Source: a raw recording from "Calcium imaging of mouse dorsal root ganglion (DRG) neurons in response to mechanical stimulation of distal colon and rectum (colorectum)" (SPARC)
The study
The authors remove mouse colorectum with its spinal nerves and DRGs still attached, keep them in warm Krebs solution, stimulate the colorectum mechanically and then chemically, and image the ganglia to characterise colorectal sensory neurons and map where they lie.

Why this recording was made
It is one of many, covering several ganglia, image layers and stimuli, and was not chosen for what it shows. It is an L6 DRG from a female mouse, 15.7 weeks, saline group (not explained further). From the file name, the stimulus is probably graded colorectal distension (steps from 15 to 60 mmHg); onset times are not recorded. VGLUT2 sensory neurons express GCaMP6f (brighter when calcium rises); only a small share of a ganglion's neurons serve the colon. Widefield. Top: fluorescence as deposited, reduced in size. Bottom: same field, aligned, showing each spot's rise over baseline relative to its surroundings (black none, white 4%), lightly smoothed; it hides field-wide changes, and movement, focus shifts or debris can light it up; rings or crescents are probably dust. 175 frames over about 35 s (timing inferred from this mouse's other recordings), one in 12 kept, so brief events can be missed. Scale unknown.

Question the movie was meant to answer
Do any neurons in this ganglion change calcium during the recording, and if so, which, when and for how long?

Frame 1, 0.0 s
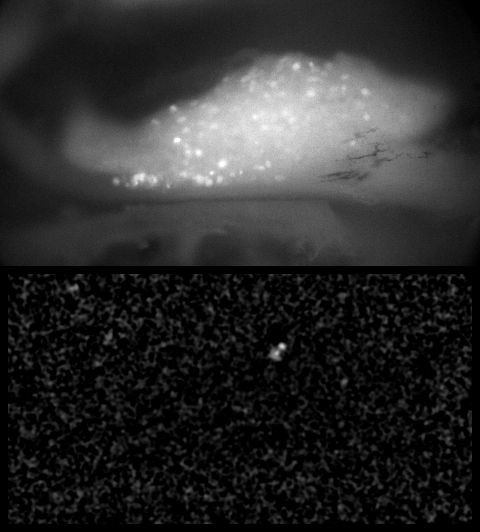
This L6 dorsal root ganglion holds the cell bodies of sensory neurons whose axons run out to the periphery and in to the spinal cord. A minority serve the colorectum. When the gut wall stretches, mechanosensitive endings fire, and spikes that reach or invade the soma open voltage-gated calcium channels, so GCaMP6f brightens. The signal falls quickly once entry stops: in this kind of preparation it separates single spikes up to about 4 Hz [PMC6513768], and only sustained firing should keep a soma bright for seconds. Distension, if that is the stimulus here, should pick out scattered stretch-sensitive somata, low-threshold ones first.

Many VGLUT2 neurons stand out as bright round somata, densest along one edge of the ganglion, over a diffuse glow from out-of-focus cells and axons. That brightness mixes reporter level, depth and resting calcium, so it does not by itself mean firing. Almost all of them sit at baseline in the change map. The exception is a small group near the opposite edge, where one compact spot touches a broader patch, probably two or more adjacent neurons with raised calcium. A much fainter spot deeper in the ganglion is uncertain. Because the group is already raised in the first frame, it could reflect spontaneous firing, activity begun before recording, or a brief focus offset; whether it decays will help decide. Nothing yet ties it to distension.

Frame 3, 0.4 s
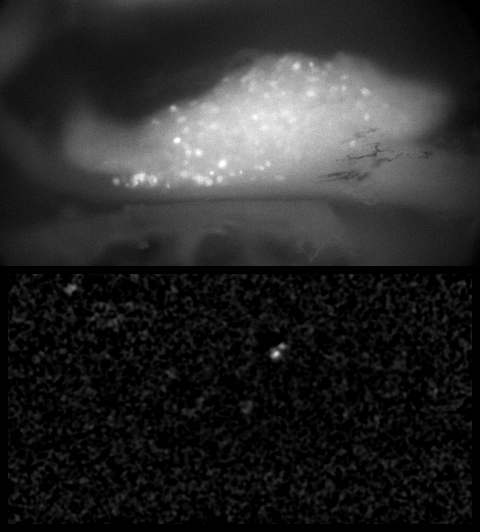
The two neighbouring sources near the ganglion edge are now diverging. The compact one has dimmed steadily over 0.4 s, while the broader patch beside it has condensed into a brighter, rounder spot about the size of a soma. A shared focus or position offset would have moved both together, and the other somata keep their places, so this favours two adjacent neurons with separate calcium time courses.

In the first cell, calcium is probably being pumped out and buffered after spikes that preceded the recording. In the second, entry probably still matches or exceeds clearance, as it would with continued firing. Both may be spontaneous, and nothing here marks a stimulus.

The uncertain spot deeper in the ganglion has faded toward the noise, so it remains unproven. A faint persistent spot lies outside the ganglion and is unlikely to be one of its neurons. The other VGLUT2 somata show no clear calcium rise, so no wider recruitment is visible.

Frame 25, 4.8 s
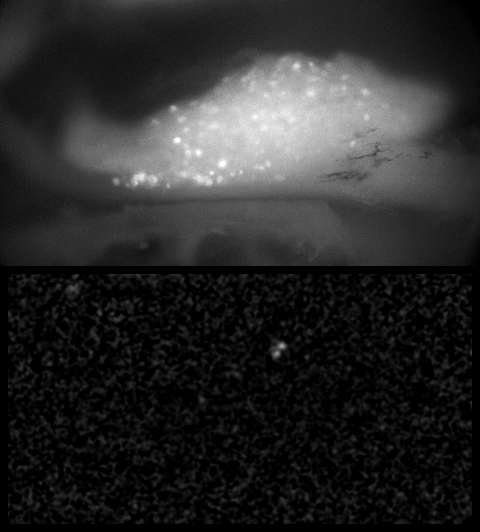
Two adjacent neurons at the middle of this edge are firing on and off, each with its own time course. The larger, inner cell is strongest at about 2.2 to 2.6 s, falls to under half by 4 s and has begun to recover. Its compact, lateral neighbour brightens by 1 to 2 s, dips near 3.6 s and recovers, so the two are now nearly equal. That corrects my earlier reading: the compact cell was not simply clearing calcium.

GCaMP6f signal lasting this long needs renewed calcium entry, so repeated firing, perhaps spontaneous, is probable. The ganglion holds still over this interval, so a tissue shift does not explain the exchange of brightness.

Other neurons fire more briefly. The deeper spot seen in the first frame returns to exactly the same place at about 1.0, 2.4 and 3.6 s, each time fading within a second, as isolated spikes or very short bursts would do. A cell farther along the same edge gives two similar transients at 2.2 and 3.3 s, and another interior neuron is raised at about 0.8 s and again from 3.4 s to now. Most VGLUT2 neurons stay at baseline.

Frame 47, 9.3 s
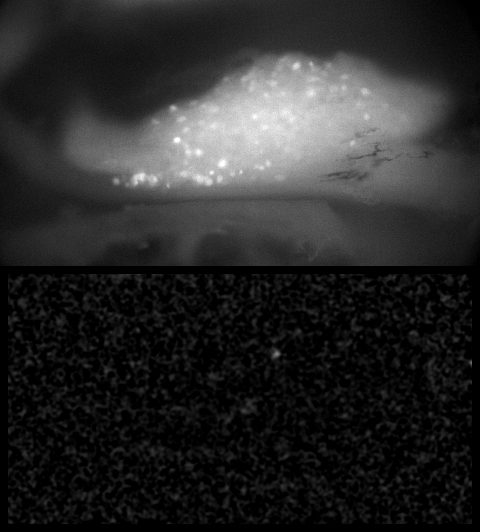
At least three neighbouring neurons at the middle of this edge now take turns, which corrects my earlier count of two. All three are visible together at 5.6 s. The lateral cell declines from 5.0 s and is down to a trace by 6.2 s. The outer cell, quiet until about 4.8 s, rises steeply after 5.4 s, peaks near 6.2 s and declines over two to three seconds. The inner cell persists, strongest at 6.2 to 7 s, dips, rebounds at 8.2 to 8.4 s and is now weakening.

The outer cell's decline is slower than calcium clearance after single spikes, so its firing probably slows gradually. Its steep rise coincides with a very small, lasting displacement of the whole ganglion at 5.4 s, as if the attached gut had pulled on it. That could be the onset of a pressure step, although no stimulus trace confirms it. The displacement is a tiny fraction of a soma, far too small to carry signal from one of these cells to the next.

An interior neuron flickers between 5.6 and 8.4 s, and the cell farther along the edge gives single transients at 5.6 and 8.6 s. The other deep spot fires at 5.4 s and then falls silent. Nearly all other VGLUT2 neurons stay at baseline.

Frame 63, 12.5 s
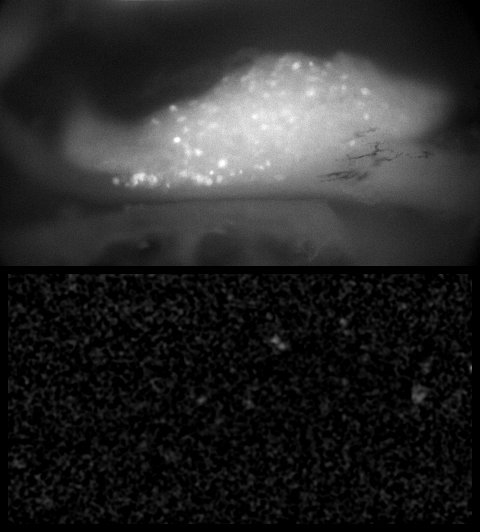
At 12.1 to 12.5 s three neurons switch on almost together: the outer and lateral cells of the mid-edge cluster and a cell at the very rim farther along. They brighten just as the whole ganglion is slightly displaced, at about 12.0 s. A similar displacement began at 5.4 s and reversed at about 10.3 s. An episode of about five seconds matches the 5 s pressure steps this kind of experiment uses [PMC6513768], so a second distension step has probably begun.

These outward sources are not the earlier ones displaced. Each has its own fixed place about a soma or more away, whereas the tissue moves by a few hundredths of that distance. The inner mid-edge cell stays raised to about 12 s, rebounding at 10.7 s, and fades as its neighbours start.

The inner cell of the farther pair fires about once a second, at 9.9, 10.7 and 11.9 s, with sharp falls between. Isolated spikes would look like this, since GCaMP6f falls within half a second. It starts before the displacement and keeps its own rhythm, so it is probably spontaneous.

Deeper in, one neuron is raised from 9.7 to 11.1 s and again now. A broad patch at the tapering end grows as the tissue shifts and matches no soma, so movement may cause it. Most VGLUT2 neurons stay at baseline.

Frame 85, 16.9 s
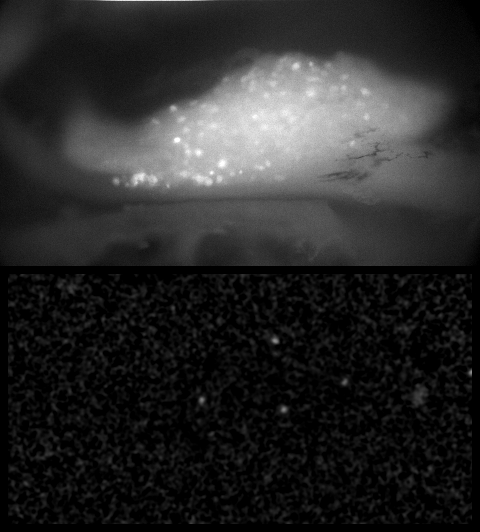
The outer mid-edge neuron now fires steadily for as long as the ganglion stays displaced. After a dip at 13.3 s it holds a plateau from 13.9 s to now, as a slowly adapting stretch receptor would during a held pressure step. The lateral cell, which started with it, has already faded by about 13.5 s, a more phasic response. The inner cell brightens from 13.7 s, peaks at 14.7 s and fades over about two seconds, a short spike burst that fits neither the start nor the end of the displacement.

At the farther rim, the inner cell gives two more brief transients, at 13.1 and 14.3 s, still roughly 1.2 s apart, and then stops. The flare at 13.1 to 13.3 s, while the mid-edge cells dip, is this cell's own rhythm rather than shared movement.

Deeper in, one neuron is raised from 14.9 s to now, a sustained discharge. A second, nearer the centre of the ganglion, climbs from about 16.3 s. The deep spot of the first seconds has been firing again since about 11.5 s, with transients at 14.3, 15.8 and 16.9 s. The far-end patch stays up with the displacement and remains doubtful as a neuron. Most VGLUT2 neurons remain at baseline.

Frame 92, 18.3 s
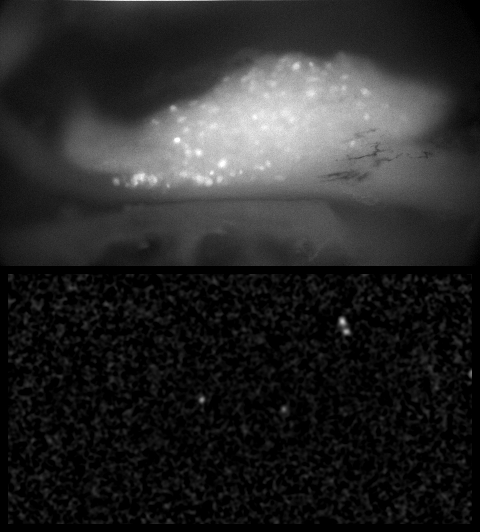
Activity changes hands just as the ganglion slips back. The displacement reverses at about 16.9 s, and within a second the outer mid-edge neuron goes from its plateau to baseline, as expected if a pressure step has ended and its endings fall quiet. That off-response makes it the best candidate so far for a stretch-sensitive colorectal afferent.

The farther rim pair does the opposite. These two cells are separate from the mid-edge cluster: the inner one fired about once a second until 14.3 s, and the outer one gave a brief transient at 12.3 s. Both rise from about 17.5 s and are strong by 18.3 s, each in its own place. Their gradual build fits GCaMP6f summing calcium entry over repeated spikes. Because they start while the tissue is returning to rest, spontaneous firing is likelier than distension. The near-simultaneous onset could mean shared input, but that is a guess.

Deeper in, two neurons dip near 17.3 to 17.7 s and recover, and the intermittent deep spot, bright at 16.9 s, fades to nothing by 17.9 s. Most VGLUT2 neurons stay at baseline, so activity remains sparse.

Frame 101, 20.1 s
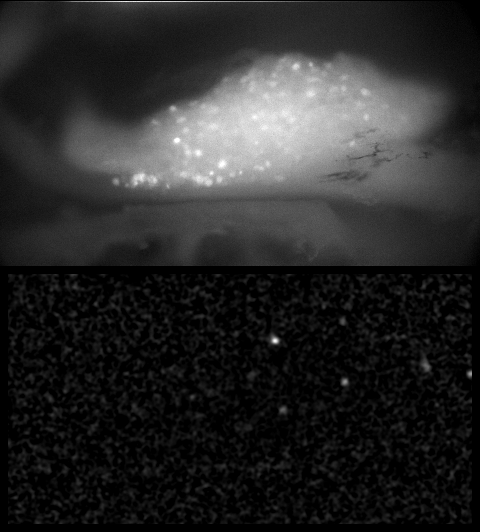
The outer and lateral mid-edge neurons switch on together again at about 18.6 s, with the ganglion newly displaced at 18.4 s. This is the third such displacement, about 6.5 s after the second, so a third pressure step is now the simplest explanation. The two cells respond differently, as they did before: the lateral one fades away over about 1.2 s, while the outer one climbs on and is brightest now. A rapidly and a slowly adapting stretch response would give this contrast.

In the farther rim pair, the inner cell peaks first and is nearly lost by 19.5 s. The outer one climbs further, stays strong to about 19.3 s, then falls to about a third, as expected when firing slows and calcium is pumped out and buffered. It was already rising before the displacement, so its link to pressure is weaker. The different endings weaken my idea of shared input.

Deeper in, the intermittent spot grows from 19.5 s, the central neuron holds and dims slightly, and a third fades. These staggered changes at fixed places are not one shared shift. The diffuse far-end patch returns without resolving into a soma, and most VGLUT2 neurons stay at baseline.

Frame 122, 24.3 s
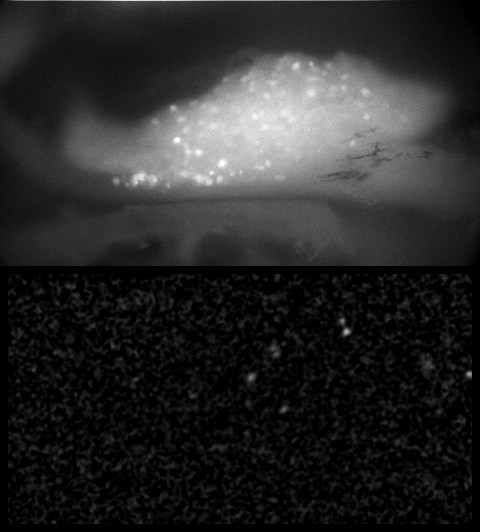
The outer neuron of the farther rim pair fires again, in several bouts rather than one rise: it peaks near 20.7, 22.3 and 23.5 s, with troughs between, and is falling now. Its inner neighbour resumes brief transients at 20.5, 21.8, 23.1 and 24.3 s, about 1.2 s apart as before. The two are side by side but keep different rhythms, which argues against optical spillover or a shared shift.

The outer mid-edge neuron is strongest at about 20.7 s and then declines over two seconds while the ganglion stays displaced, as firing adapts to a held stretch. When the tissue returns at about 23.4 s it soon drops toward baseline, the same off-response as after the previous step.

At 24.3 s the brighter signals at both rim sites are on the inner side. That is not a displacement: the inner mid-edge cell is giving a small transient in its usual place, and the inner farther cell is at one of its regular peaks.

Deeper in, an interior neuron active since early in the recording now has a bright neighbour, raised from about 19 s and strongest near 23 s; both are weak by 24.3 s. A new interior source gives brief transients at 22.4 and 23.5 s and is rising again. Most VGLUT2 neurons stay at baseline.

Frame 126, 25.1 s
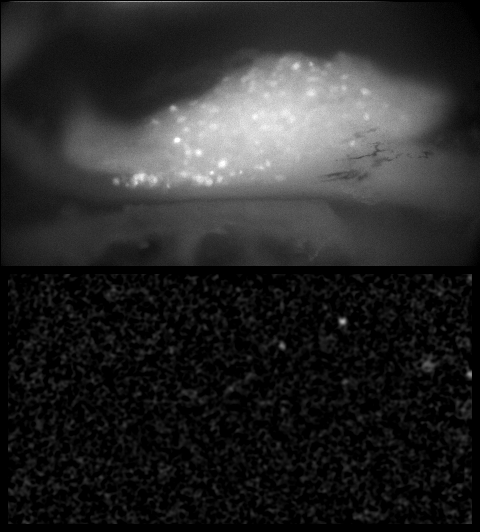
Two rim neurons switch on together at about 25.0 s as the ganglion is displaced for a fourth time. At the farther rim the outer cell jumps from its lowest level at 24.7 s, and in the mid-edge cluster the lateral cell goes from baseline to bright by 25.1 s, with the outer cell just starting. The same cells were on at the displacements at 12 and 18.5 s, though the farther cell was already rising before 18.5 s. A fourth pressure step acting on stretch-sensitive endings is therefore likelier than a shift carrying their signals: the tissue moves by only a small part of a soma, while each cell appears in its established place.

The losses just before it fit firing that has paused. The inner cell of the farther pair falls from its 24.3 s peak to a trace by 24.9 s, as after each of its earlier transients. The inner mid-edge cell fades as well. Deeper in, two interior neurons lose much of their signal over 0.4 to 0.6 s, a rate GCaMP6f allows when only a few spikes have loaded the soma. The other VGLUT2 neurons remain at baseline.

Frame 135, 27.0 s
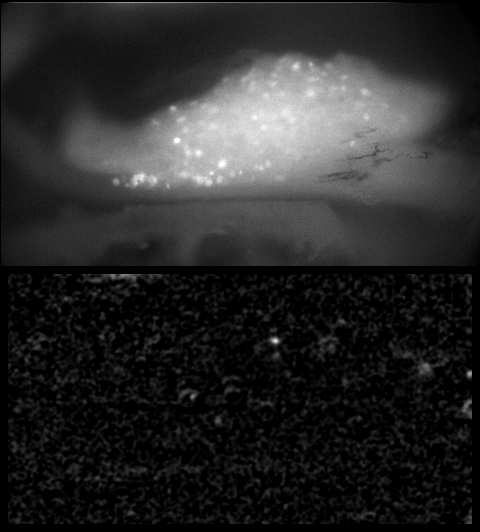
The probable fourth pressure step separates the rim neurons by how they adapt. The lateral mid-edge cell peaks at 25.3 s and is mostly gone within a second, a phasic response. The outer mid-edge cell takes over by 25.5 s and stays bright to now, a sustained one, as in the second and third episodes. Each keeps its own place, so this is a handover between two neurons and not one soma sliding.

At the farther rim the outer cell brightens from 25.1 s to a peak at about 25.7 to 25.9 s, then fades steadily to about a quarter by 27.0 s. That fits a spike burst that slows and stops while calcium is cleared, even though the ganglion is still displaced. Its inner neighbour, which had been firing about every 1.2 s, is now silent.

Deeper in, one source fires briefly at 25.7 s. Another stays raised but sits on a dust-like crescent, so its level is unreliable. The broad patch inward of the farther rim pair rises only now, with the larger displacement, and like the changing far-end patches resolves into no clear soma; movement probably contributes to both. Most VGLUT2 neurons remain at baseline.

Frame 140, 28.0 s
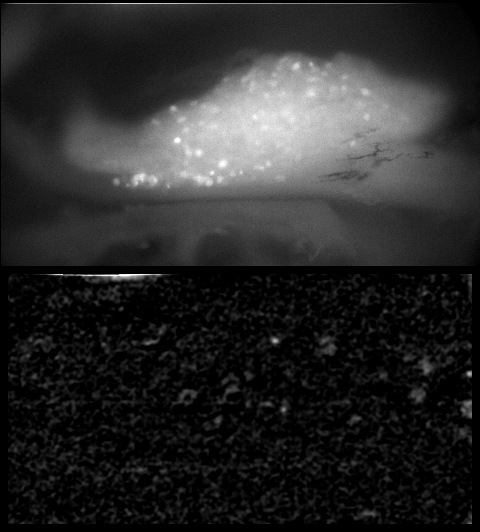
The outer mid-edge neuron is slowly adapting: its signal holds through about 27.4 s and has fallen only to roughly four-fifths by 28.0 s, although the ganglion is still displaced. Spikes must still be arriving, since GCaMP6f would fall within a second or so without them. The fainter source just inward of it is the cluster's inner cell, which gives one small transient around 27.0 to 27.2 s and fades by 27.6 s. In the farther rim pair, the outer neuron's signal is down to a trace, which nearly completes its transient.

Deeper in, a compact source emerges at 27.6 s and is clearer by 28.0 s. It lies exactly where the central interior neuron was raised from about 16.5 to 26.5 s, so renewed firing of that cell is likelier than a new recruit. It comes back, however, as the dust-like crescents sharpen and the border of the field lights up with a further shift of the tissue, so part of the change could be optical. The same caution applies more strongly to the broader patch inward of the farther rim pair and to the second diffuse patch at the tapering end; neither resolves into a soma. Most VGLUT2 neurons stay at baseline.

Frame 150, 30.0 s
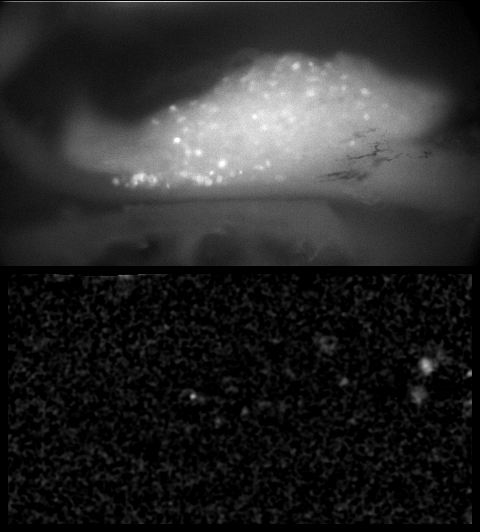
The outer mid-edge neuron adapts out before the stretch ends: its signal falls in place to about a quarter by 29.2 s, flickers once, and is weak at 30.0 s, while the ganglion stays displaced until about 29.9 s. Firing that slows under a held pressure would do this.

The central interior source does not hold steady. It peaks at about 28.2 s, drops to half by 28.8 s and rebounds near 29.3 s, like a neuron firing at intervals, but the crescents and bright border last throughout, so I give it limited weight. Another interior source gives one transient at 28.2 to 28.4 s.

A better case is an interior cell that brightens from about 29.0 s on the edge of a dust-like crescent, then stands alone as a compact spot at 30.0 s, when the crescents and most of the border signal abruptly vanish as the field shifts back. It lies where a source was already raised near 20 to 23 s. Surviving the shift favours a soma loading calcium.

At the tapering end, the outer of the two diffuse patches brightens from about 29.2 s and is now stronger and more compact. An active neuron below focus could look like this, although no distinct VGLUT2 soma is visible there. Most other neurons stay at baseline.

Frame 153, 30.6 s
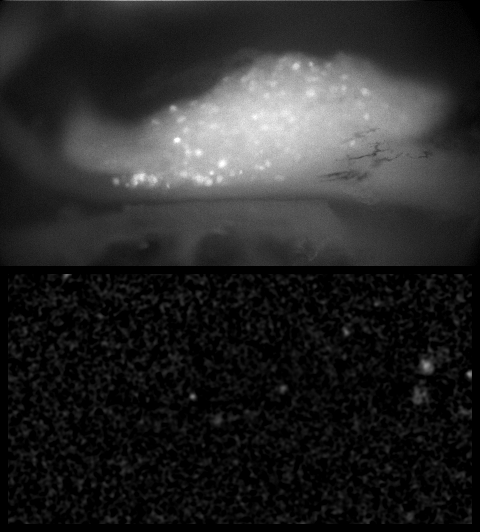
The interior neuron candidate passes a further test: its compact spot stays in place from 30.0 to 30.6 s, dimming by about a quarter, with no crescents around it. That strengthens the case for a soma with raised calcium. Its slow decline suggests that some spikes are still arriving, since the signal from single spikes falls faster than this. The last trace of the outer mid-edge neuron goes over the same interval, now that the ganglion has slipped back and the stretch has probably ended.

The inner cell of the farther rim pair returns in its own place at 30.4 to 30.6 s, its first transient since about 24.3 s. A second interior spot is barely visible at 30.4 s and clearer at 30.6 s, too brief yet to count. Of two weaker interior spots that fade by 30.4 s, one is the intermittent deep cell ending a transient that peaked at 30.0 s. A fainter, broader patch nearby recurs and could be an out-of-focus cell, while a ring-like patch fades as the field settles.

At the tapering end, the outer patch holds until 30.4 s, then weakens, and its partner breaks up, so my suggestion of a neuron below focus gains no support. Most VGLUT2 neurons remain at baseline.

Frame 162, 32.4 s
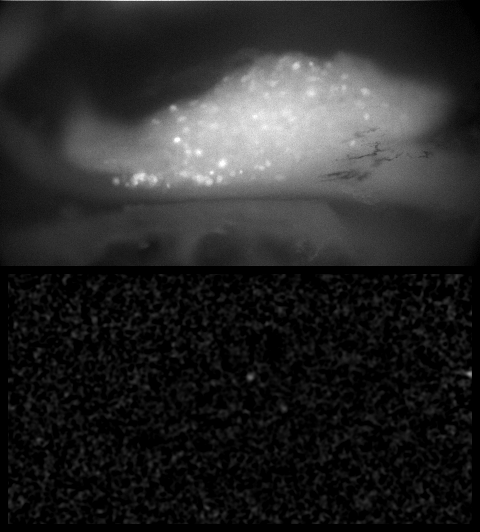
The ganglion settles back toward baseline now that it is no longer displaced, and the sparse firing that remains looks spontaneous. The interior neuron candidate keeps its place and fades smoothly, to about 60% of its 29.8 s peak at 31.0 s and to a trace by 31.6 s. A decline spread over nearly two seconds fits firing that slows and stops while calcium is cleared, so I hold that reading more firmly. The second interior spot fades out by about 31.4 s. The inner cell of the farther rim pair peaks at 30.6 s and is gone just after 31.0 s, one of its usual brief transients.

The two diffuse patches at the tapering end fade together over one to two seconds. Out-of-focus neurons clearing calcium could do this, but their shared decline also fits tissue drifting back into position.

Two interior cells that fired earlier return to their own places: the central one from about 31.6 s, already weaker now, and one deep to the mid-edge cluster from 32.2 s, still clear at 32.4 s. Return to the same sites with the tissue nearly still favours spikes over movement. Most VGLUT2 neurons remain at baseline, with no sign of wider recruitment.

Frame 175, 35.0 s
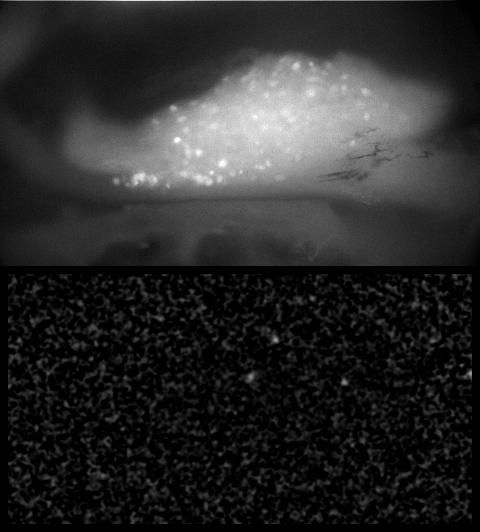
Two identified neurons fire as the recording ends, with no displacement of the ganglion to suggest a stimulus. The interior cell deep to the mid-edge cluster, clear at 32.4 s, dips to half at 32.8 s, returns by 33.2 s, is strongest at 33.8 s, drops to under half at 34.4 s and recovers by 35.0 s. Intermittent spikes refilling the soma would give this, and GCaMP6f is quick enough for each dip to be ordinary clearance.

The source that appears from about 34.2 s and strengthens to 35.0 s is not interior: it lies at the outer mid-edge neuron, which had followed each displacement. Firing now, without one, it must also be able to discharge spontaneously or respond to something unseen. The intermittent deep spot, visible at 32.8 s and faintly near 34.4 s, is clear again at the end, though background grain is stronger there. Another interior source is raised from 33.0 s, peaks near 34.2 s and fades.

Most VGLUT2 neurons never join in. The outer mid-edge neuron, and less clearly its lateral neighbour and the outer farther rim cell, tie part of the activity to the probable pressure steps; the inner farther rim cell and the deep spot fire at their own times, most likely spontaneously.

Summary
In this L6 ganglion, sensory-neuron spikes admit calcium through voltage-gated channels and brighten GCaMP6f, which falls again within a second once firing stops. About ten neurons change, each at a fixed place, most clearly along the edge opposite the densest bright somata. Three share a mid-edge cluster, two form a pair at the farther rim, and at least five lie deeper.

The whole ganglion is nudged slightly four times, at about 5.4, 12.0, 18.4 and 25.0 s, each time for about 5 s. Published work on this kind of preparation used 5 s steps of 15, 30, 45 and 60 mmHg [PMC6513768], so these are probably the pressure steps. Two other distension recordings of this ganglion show similar episodes, while two mucosal-flow recordings show one long displacement.

Movement is not the main cause of the compact signals. The tissue moves by much less than the distance between neighbouring cells, and several of the same sites light up in other recordings, one of them almost motionless. Movement does probably contribute to the diffuse far-end patches, the patch inward of the farther rim and the crescents at 25 to 30 s. Most VGLUT2 neurons never changed clearly.

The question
Yes, a few neurons do. The outer mid-edge cell rises with all four displacements, stays up for two to five seconds, and falls as it adapts or soon after the tissue returns; it also fires at 34.2 to 35.0 s without one. The lateral mid-edge cell is active from 0 to 6 s, then gives bursts of one to two seconds at 12.1, 18.6 and 25.1 s. The outer farther rim cell rises at 12.1 and 25.1 s, but begins its long active period at 17.5 s, before the third displacement. The inner mid-edge cell fires from 0 to 12 s and at 14.7 s, and the inner farther rim cell gives brief transients, often about 1.2 s apart, mostly before 25 s. Interior cells fire for half a second to several seconds. The two inner rim cells and the interior ones show no consistent link to the steps. Onsets are good to about 0.2 s, and single spikes may be missed. Without a pressure trace, colonic identity is probable for the outer mid-edge cell and unproven for the rest.

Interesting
1. The outer mid-edge cell behaves like a low-threshold, slowly adapting stretch afferent, and its lateral neighbour like a more phasic one. Afferents that respond to all four pressures are classed as low-threshold muscular or muscular-mucosal [PMC6513768]. Moderate confidence for the first, lower for the second, whose step response repeats in one of two other distension recordings. Traction on the nerve as the gut moves is an alternative. Test with a pressure trace, and with traction without distension.

2. Two cells fire at their own rhythm: the inner farther rim cell often about every 1.2 s, and a deep cell every one to two seconds, both with long pauses. The deep cell is also active during mucosal flow. Spontaneous discharge is likely; periodic gut-wall contraction could also drive them. Moderate confidence in the firing, low in its origin. Test by cutting the pelvic nerve, by relaxing the gut muscle, and with full-rate traces.

3. The densest bright somata stay near baseline, while active sites often match no bright soma. Low resting calcium may make responses easier to detect, or the bright cells may innervate other targets; in other work only about 3% of labelled DRG neurons projected to the colorectum [PMC6513768]. Moderate confidence in the pattern, low in its cause. Test with high-potassium depolarisation and retrograde tracing from the colon.

